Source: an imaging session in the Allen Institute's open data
# Inhibitory neurons near the surface of visual cortex stay most active for the pictures a learning mouse tends to miss

A picture flashed again and again might be expected to drive cortical inhibition in a train of pulses. In this mouse, partway through learning a visual task, the deeper inhibitory neurons of primary visual cortex did pulse with each flash. Cells near the surface pulsed only weakly. Their calcium settled over a few seconds at a level that depended on the picture, and stayed there through the grey gaps between flashes. That level was highest for three of the eight pictures, and changes to those pictures were the ones the mouse tended to miss.

The mouse also supplied an unplanned experiment. At minute 33 it all but gave up the task and began to sprint. The cells' picture preferences survived this almost untouched, so they are not a by-product of licking or reward.

## The cells and the task

Other work divides cortical inhibitory neurons into a few families. Parvalbumin cells inhibit the cell bodies of excitatory neurons and track local activity quickly. Somatostatin cells inhibit dendrites and favour large, strong stimuli. VIP cells mainly inhibit somatostatin cells, which inhibit them in return. Layer 1, at the surface, contains neurogliaform and related cells that deliver slow inhibition. VIP cells are concentrated near the top of layer 2/3, and parvalbumin and somatostatin cells become commoner below.

In this four-month-old male, the calcium indicator jGCaMP8s was targeted to all inhibitory neurons, so no cell's family is known. Eight planes were imaged about 11 times a second for an hour. They yielded 364 neurons, after counting once the cells seen in two planes and leaving out those near the drifting edge of the field. I call the 173 at depths of 20–124 µm upper cells and the 191 at 168–276 µm deeper cells. Activity is given as percentage change in fluorescence (ΔF/F), and differences as percentage points.

Eight natural pictures were used. One was flashed for 250 ms every 750 ms, typically for about 10 seconds, until another replaced it. Licking within about 0.75 s of a change counted as a report and earned water. This is the first training stage that uses natural pictures. There were 291 changes, of which 17 came with free water and were not scored. For 33 minutes the mouse ran at about 26 cm/s and reported 67 of 123 changes (54%), while starting to lick on about 10% of unchanged flashes. Afterwards it reported 11 of 151.

## 1. Three pictures hold most cells at a higher level

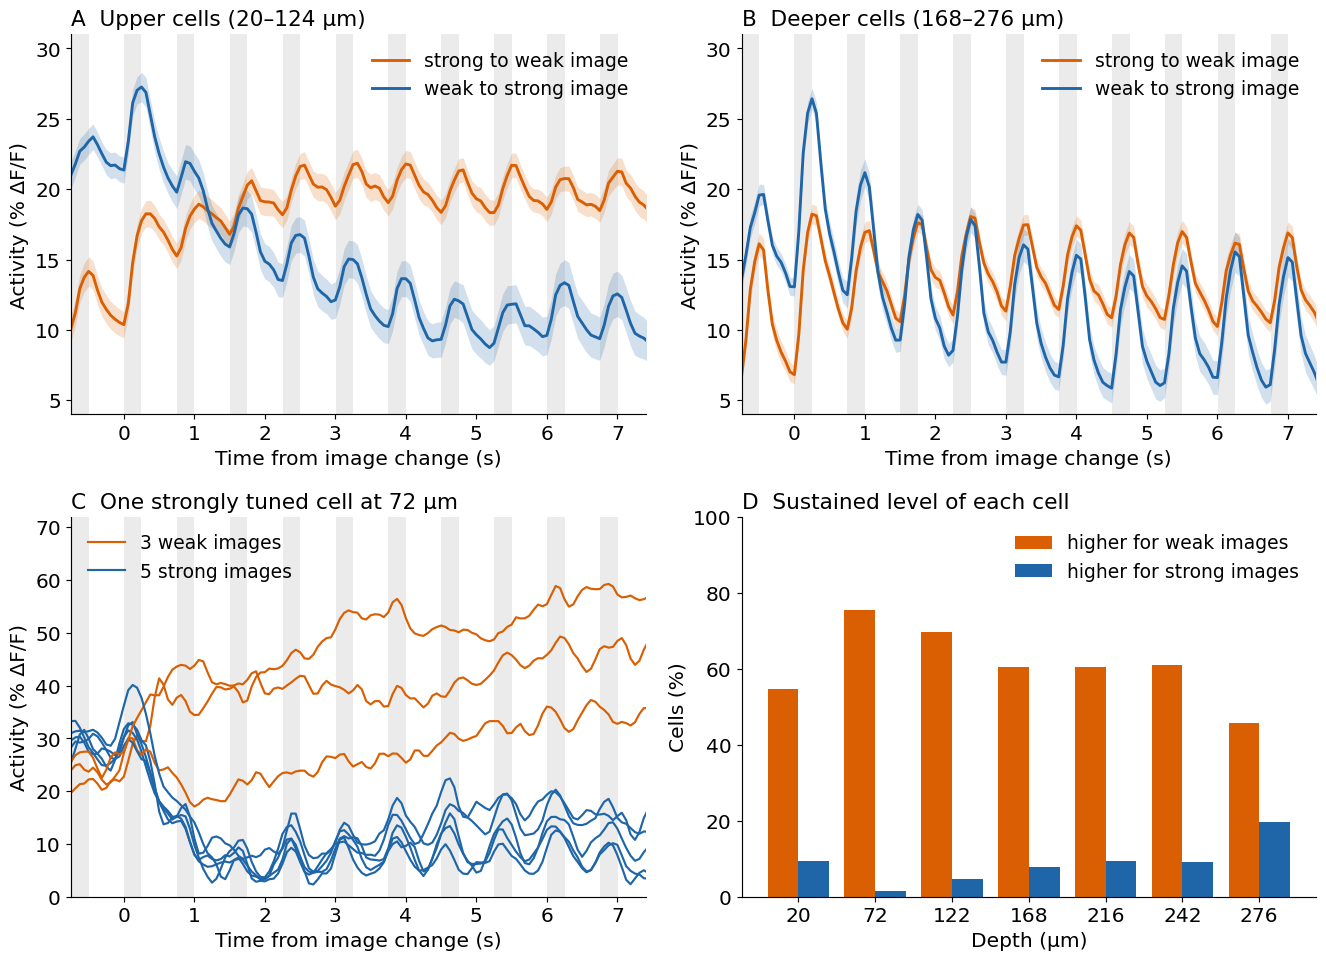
*Activity around a change of picture. A and B show unrewarded changes during running. Grey bars mark flashes. Bands and error bars in all figures are standard errors.*

Most cells (333 of 364) brightened with each flash. In deeper cells the pulse was half grown after about 90 ms for most pictures. Its median size was 6.6% in deeper cells and 2.6% in upper cells, although the two groups were imaged with different beams, which may affect absolute sizes. Some of the pulse belongs to the surrounding mesh of inhibitory axons and dendrites, the neuropil. With that glow fully removed, the pulses were 3.6% and 1.0%.

Every cell also had a sustained level, averaged over flash and gap, that differed between pictures more than shuffled labels allow. In the typical upper cell, the best and worst pictures lay 21 points apart, about eight times the size of its pulse. In the typical deeper cell the spread was 17 points, or two and a half pulses.

Three pictures gave deeper cells smaller pulses than the other five, 5.2% against 7.8%. I call them weak and strong. The names describe these repeated pulses only. The pictures themselves were not available, and two of the weak three evoked ordinary responses on their first flash. Peaks were similar for both sets, and the main difference was how far activity sank between flashes.

The weak pictures produced the higher sustained level in 227 cells, and the strong pictures in only 30. Among upper cells the count was 118 to 8, and the average gap was 8.5 points, against 3.8 in deeper cells. The bias was commonest at 72 µm, where three quarters of cells showed it. Across the eight pictures, the larger the pulse in deeper cells, the lower the level in upper cells (r = −0.73). This is largely one effect seen twice, since sinking less between flashes both shrinks a pulse and raises a level.

Movement does not explain the preference. The gap in upper cells was 9 points during standing, 11 during ordinary running and 11 during sprints, all compared late in the session and away from licks. It appeared in raw fluorescence and survived full removal of neuropil.

Are these cells driven by weak pictures, or suppressed by strong ones? Only 5 cells dipped with each flash, or 34 with neuropil fully removed, but slow calcium could hide brief suppression. The two brief periods of blank screen disagree. After the task, 73% of the weak-preferring upper cells were more active on a blank screen than during strong pictures, as suppression predicts. Before the task, only 28% were.

A possible mechanism is competition between inhibitory families. VIP cells are known to favour low contrast and to be suppressed by high contrast, while somatostatin cells do the reverse (Millman and colleagues, eLife, 2020). Strong pictures could recruit somatostatin cells that hold down VIP and layer 1 cells. The 30 strong-preferring cells, commonest in the deepest plane, are candidates for that role. These identities are a guess, and a preference shared by 62% of all cells must extend beyond VIP cells.

## 2. Calcium in upper cells carries the previous picture for seconds

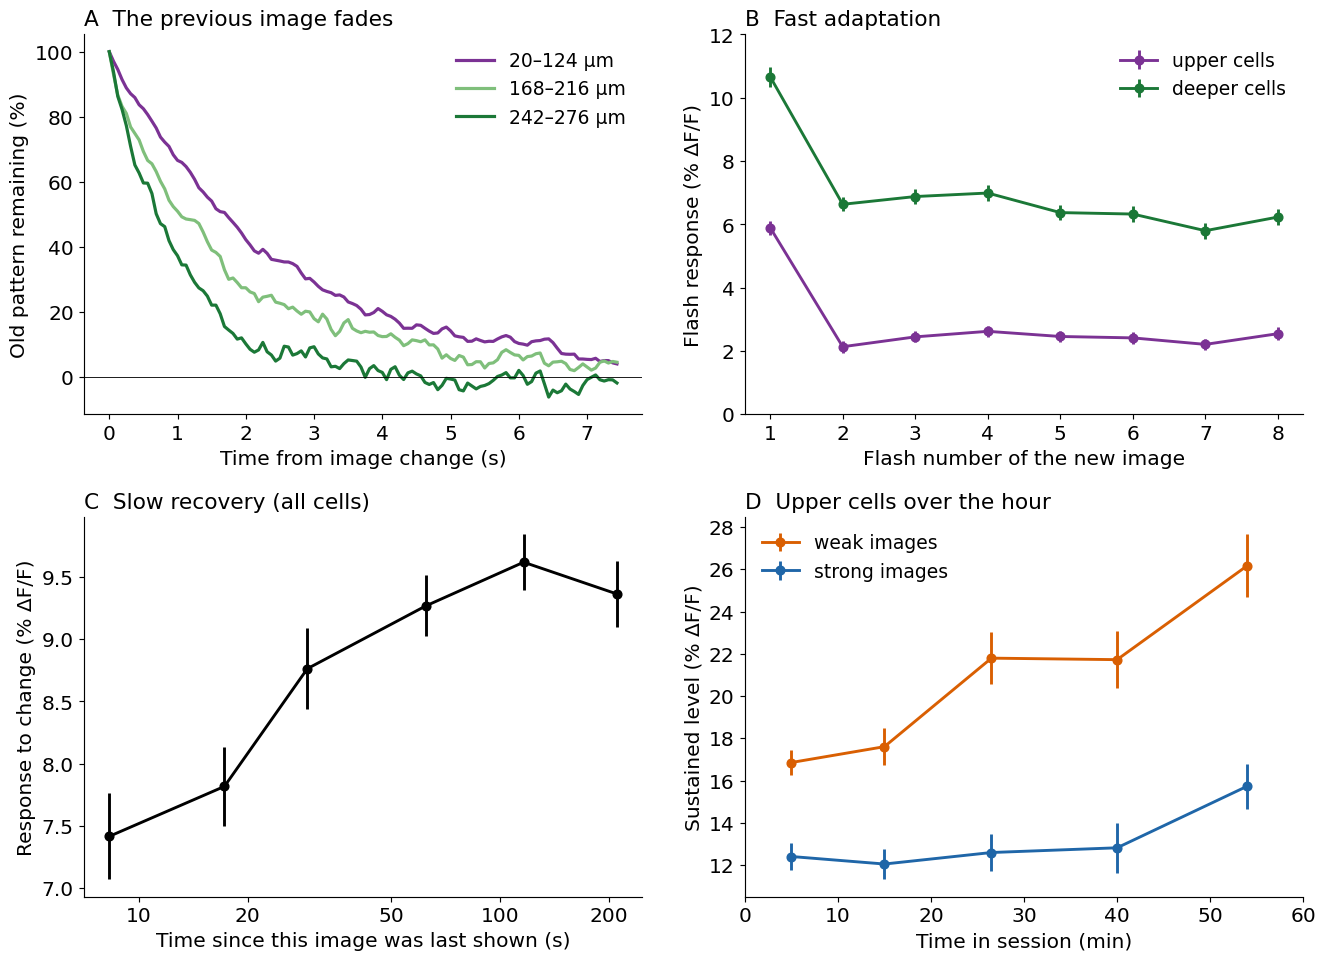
*Four kinds of history. C is adjusted for picture, running speed and time in the session. D includes only ordinary running.*

Once a picture had been repeated a few times, calcium late in the grey gap identified it on 99.6% of held-out flashes, where chance is 12.5%. Running and licking alone gave 12%. The patterns were stable enough that those from the first 33 minutes identified 99% of pictures during the later sprints.

After a change, the old pattern faded at a rate that depended on depth (panel A). It took about 1.75 s to halve in upper cells, 1.3 s at 168 µm, 1.0 s at 216 µm and 0.7 s at 276 µm. Upper cells retained 29% of it after 3 s and about 10% after 6 s, eight flashes into the new picture. Removing neuropil left these times almost unchanged.

This need not be a memory held in spikes. Calcium outlasts firing, and with each cell's own slow decay discounted, the old pattern was gone by the second flash. Brighter cells, which may hold more indicator, were somewhat slower. Slow cells also had smaller pulses relative to their level (rank correlation −0.54), as expected if calcium smooths pulsed firing into a plateau. The gradient probably reflects the changing mix of cell types with depth, through their calcium handling, their firing or both.

## 3. Adaptation takes one flash to set in and about a minute to wear off

The first flash of a new picture evoked 1.7 times the response to a well-repeated one in deeper cells, and 2.4 times in upper cells (panel B). These figures come from 116 changes, mostly after minute 33, during which the mouse kept running and did not lick. The boost was significant in 237 cells, or 141 with neuropil fully removed, and only 2 cells showed the reverse. By the second flash it was essentially gone.

Recovery was far slower (panel C). On 48 changes the display went back to the picture shown just before the current one, typically after 9 s away. The population response was then 19% smaller than for other changes (p < 0.001). It averaged 7.4% for a picture seen within the last 12 s, 8.8% after 20–40 s, and 9.3–9.6% after more than 40 s. Leftover calcium is an unlikely cause, since activity just before these returns was not raised. The deficit appeared both before and after minute 33.

The mouse was slower on these returns. While working, it reported 6 of 20 in time, against 61 of 103 other changes (p = 0.01, comparing like pictures). Counting every lick within a second, the difference was no longer significant (12 of 20 against 75 of 103), but the median lick came at 0.66 s instead of 0.45 s. The sample is small.

The likely mechanism is adaptation of the excitatory pathways that each picture uses, inherited by the inhibitory cells they feed. Depressing synapses capture the adaptation and some of the errors in this task (Hu and colleagues, PLoS Computational Biology, 2021). That model's synapses recover in about 1.5 s, so a trace that lasts tens of seconds and survives an intervening picture needs a slower process. The cells signal how recently a picture was seen, which is an imperfect guide to whether it has just changed.

## 4. The preference for weak pictures doubles within the hour

At comparable running speeds, upper cells separated weak from strong pictures by 4.4 points in the first ten minutes, 9.2 points in minutes 20–33 and 10.4 points in the last quarter of an hour (panel D; trend p = 0.007). Most of the growth came before the mouse quit. Meanwhile the pulse in deeper cells did not wear down at all, measuring 6.8% at the start and 7.0% at the end. The pulse in upper cells shrank from 3.7% to 2.8%.

The tissue drifted during the hour, but the gap widened both in cells that brightened and in cells that dimmed, and in raw fluorescence too. When pauses and licking were included, the trend over the first 33 minutes alone was only marginal.

Experience is known to move VIP cells from being driven by novel pictures to being suppressed by familiar ones and active between flashes (Garrett and colleagues, eLife, 2020). The growing level and shrinking pulse could be an early step along that path. That is a guess, and a slow change in thirst or arousal would fit as well.

## 5. The cells' favourite pictures are hard for the mouse, but single responses say little about its choice

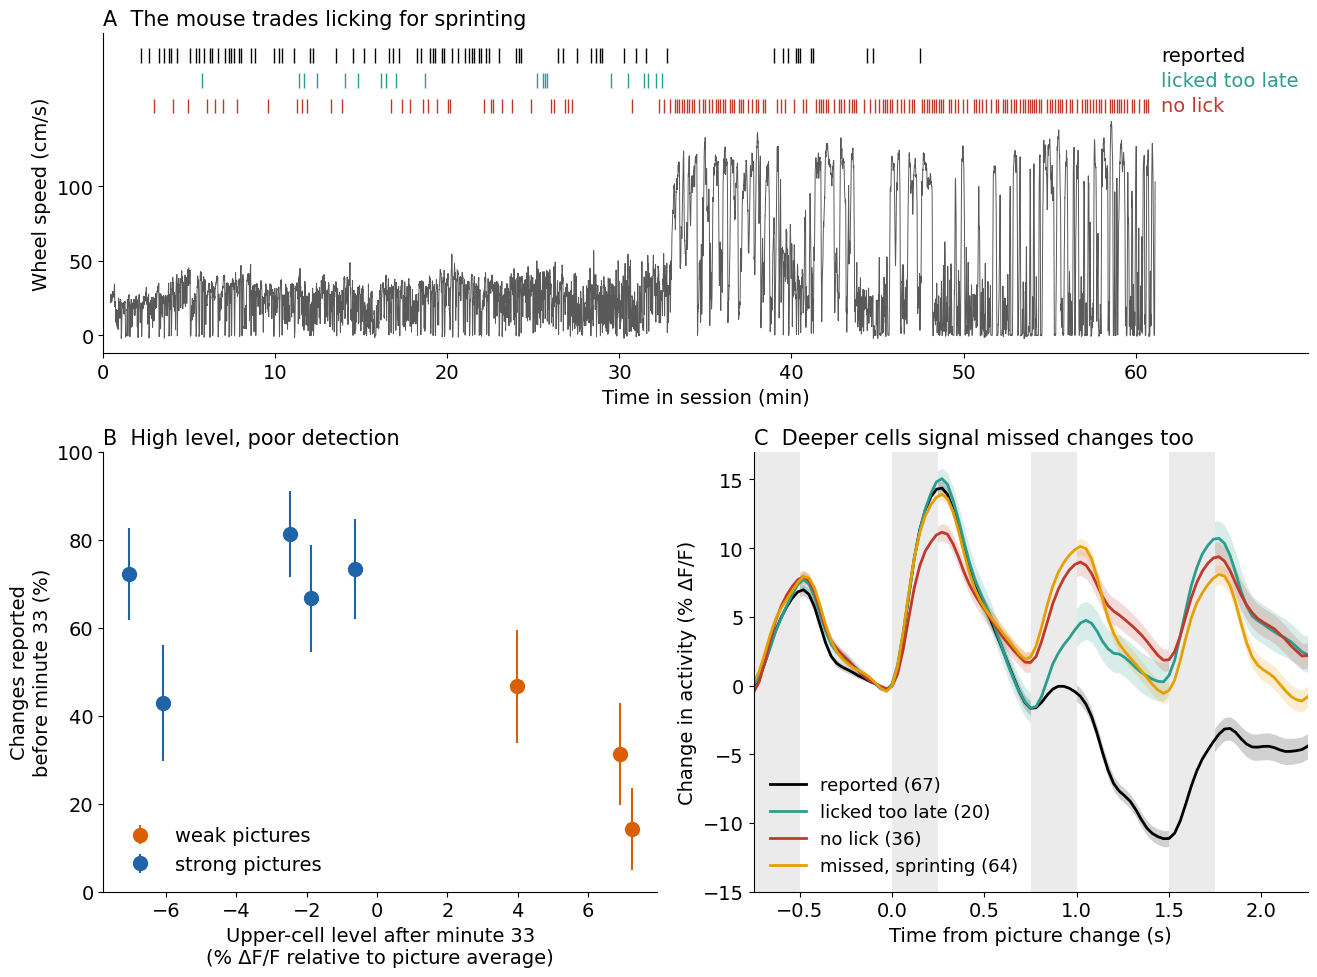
*A, speed and the outcome of each change. Late licks came within one second. B, one point per picture. C, deeper cells around changes before minute 33 and during the later sprints, with trial counts.*

While working, the mouse reported 68% of changes to strong pictures (53 of 78) and 31% of changes to weak ones (14 of 45). Many misses were merely slow. On 16 of the 25 missed strong pictures, but only 4 of the 31 weak ones, it licked just after the deadline. Counting these, it noticed 88% and 40%. The preceding picture mattered too. Weak pictures were reported on 7 of 33 changes from a strong picture, but on 7 of 12 from another weak one.

The upper-cell level for each picture, measured after the mouse had largely stopped licking, ran opposite to its earlier success with that picture (r = −0.70, p = 0.05). With eight pictures and several measures tried, this is only suggestive. The repeated pulse in deeper cells tracked success about as well (r = 0.67), and the response to the change itself slightly less (r = 0.58, not significant).

Deeper cells responded more when the mouse licked, promptly or late, than when it did not, 12.6% against 9.8%. That difference shrank to under one point, about the size of its uncertainty, once the pictures involved, speed and time were taken into account. The upper-cell level just before a change did not predict the outcome either.

After minute 33 the wheel exceeded 80 cm/s for 39% of the time, at a median of 112 cm/s. The mouse reported none of the 64 changes that arrived during sprints. Deeper cells nevertheless responded with 12.1%, as strongly as on rewarded trials. Engagement may still matter, since misses during ordinary running in this period evoked only 8.8%, and sprinting could have masked a loss.

The simplest reading is that some property of the pictures, perhaps contrast, sets both the inhibitory level and the ease of detection. Nothing here shows that inhibition causes the misses. Whether a signalled change becomes a lick is probably settled elsewhere.

## 6. Running lifts nearly all cells, and sprinting divides them

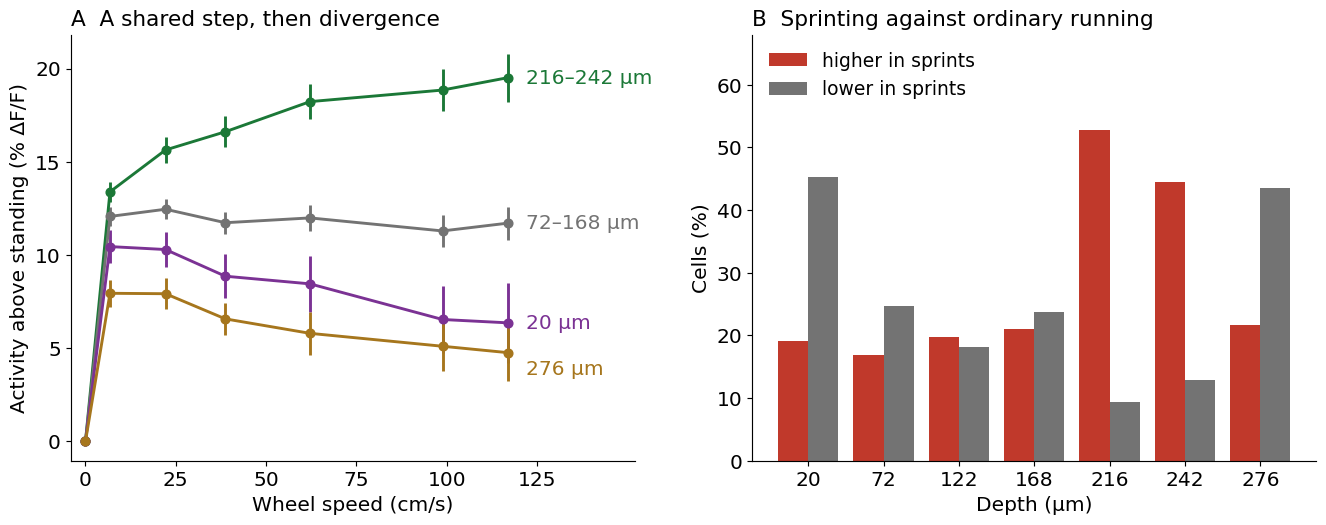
*Activity against speed after minute 33, away from licks and adjusted for the picture shown.*

Going from standing to ordinary running raised activity in 319 of 364 cells, by 12 points on average, and significantly lowered it in almost none. Three quarters of cells still rose with neuropil fully removed. The pulse in deeper cells grew from 4.6% to 7.1%. This agrees with reports that running excites VIP, somatostatin and parvalbumin cells alike during visual stimulation (Pakan and colleagues, eLife, 2016).

A further, nearly fivefold increase in speed, from 23 to 112 cm/s, changed the population average by less than one point. That flat average hid about 100 cells that rose and roughly as many that fell. Rising cells were concentrated at 216–242 µm, where 52 of 107 rose. Falling cells predominated at 20 µm (19 of 42) and at 276 µm (20 of 46).

Cells largely kept their behaviour from early to late sprints (r = 0.84), and the split survived removal of neuropil. Brain movement is a serious rival at such speeds. In 48 cells seen in two planes 4 µm apart, whose sensitivity to focus could be measured, a shift in focus explained only about a tenth of the variation in sprint effects. Other depths could not be checked this way.

Two inputs could produce this pattern. A broad arousal signal, perhaps cholinergic, would saturate once the mouse is moving. A graded speed signal would reach a subset of cells, which might then inhibit the others. State modulation is known to differ between fine inhibitory subtypes (Bugeon and colleagues, Nature, 2022), which could explain the layering. The depth pattern rests on one field of view.

## 7. Success is followed by a widespread drop in inhibitory activity

Correct responses were followed by broad suppression (black trace in the behaviour figure). About 1.5 s after a reported change, 297 cells were below their earlier level and only 7 were above it. The average fall was 9 points, about as large as the gap between weak and strong pictures in upper cells. Activity largely recovered over the next two seconds as running resumed.

Stopping alone reproduces about half of this. Stops with neither licks nor water lowered activity by 4.5 points within about a second, against 9 for rewarded stops, and largely in the same cells (r = 0.63). The probable mechanism is withdrawal of the running-related drive. The unrewarded stops were more gradual and nearly all came after minute 33, so the remaining difference cannot be assigned to reward itself.

## What this suggests about the circuit

In this one mouse, the calcium of inhibitory neurons showed two visual features on top of a shared drive from running. A fast pulse, clearest in deeper cells, marked each flash and was largest for pictures not seen lately. A slow level, dominant near the surface, reflected which picture had been on the screen for the past few seconds and favoured the weak ones. The two may be less distinct in firing than in calcium.

If the upper cells are mostly VIP cells, their high level would release excitatory neurons from inhibition, and so might partly compensate for hard pictures. If they are mostly neurogliaform cells, it would damp dendrites and could make those pictures harder still. Telling these apart requires the cells' molecular identities and a recording of their excitatory targets.

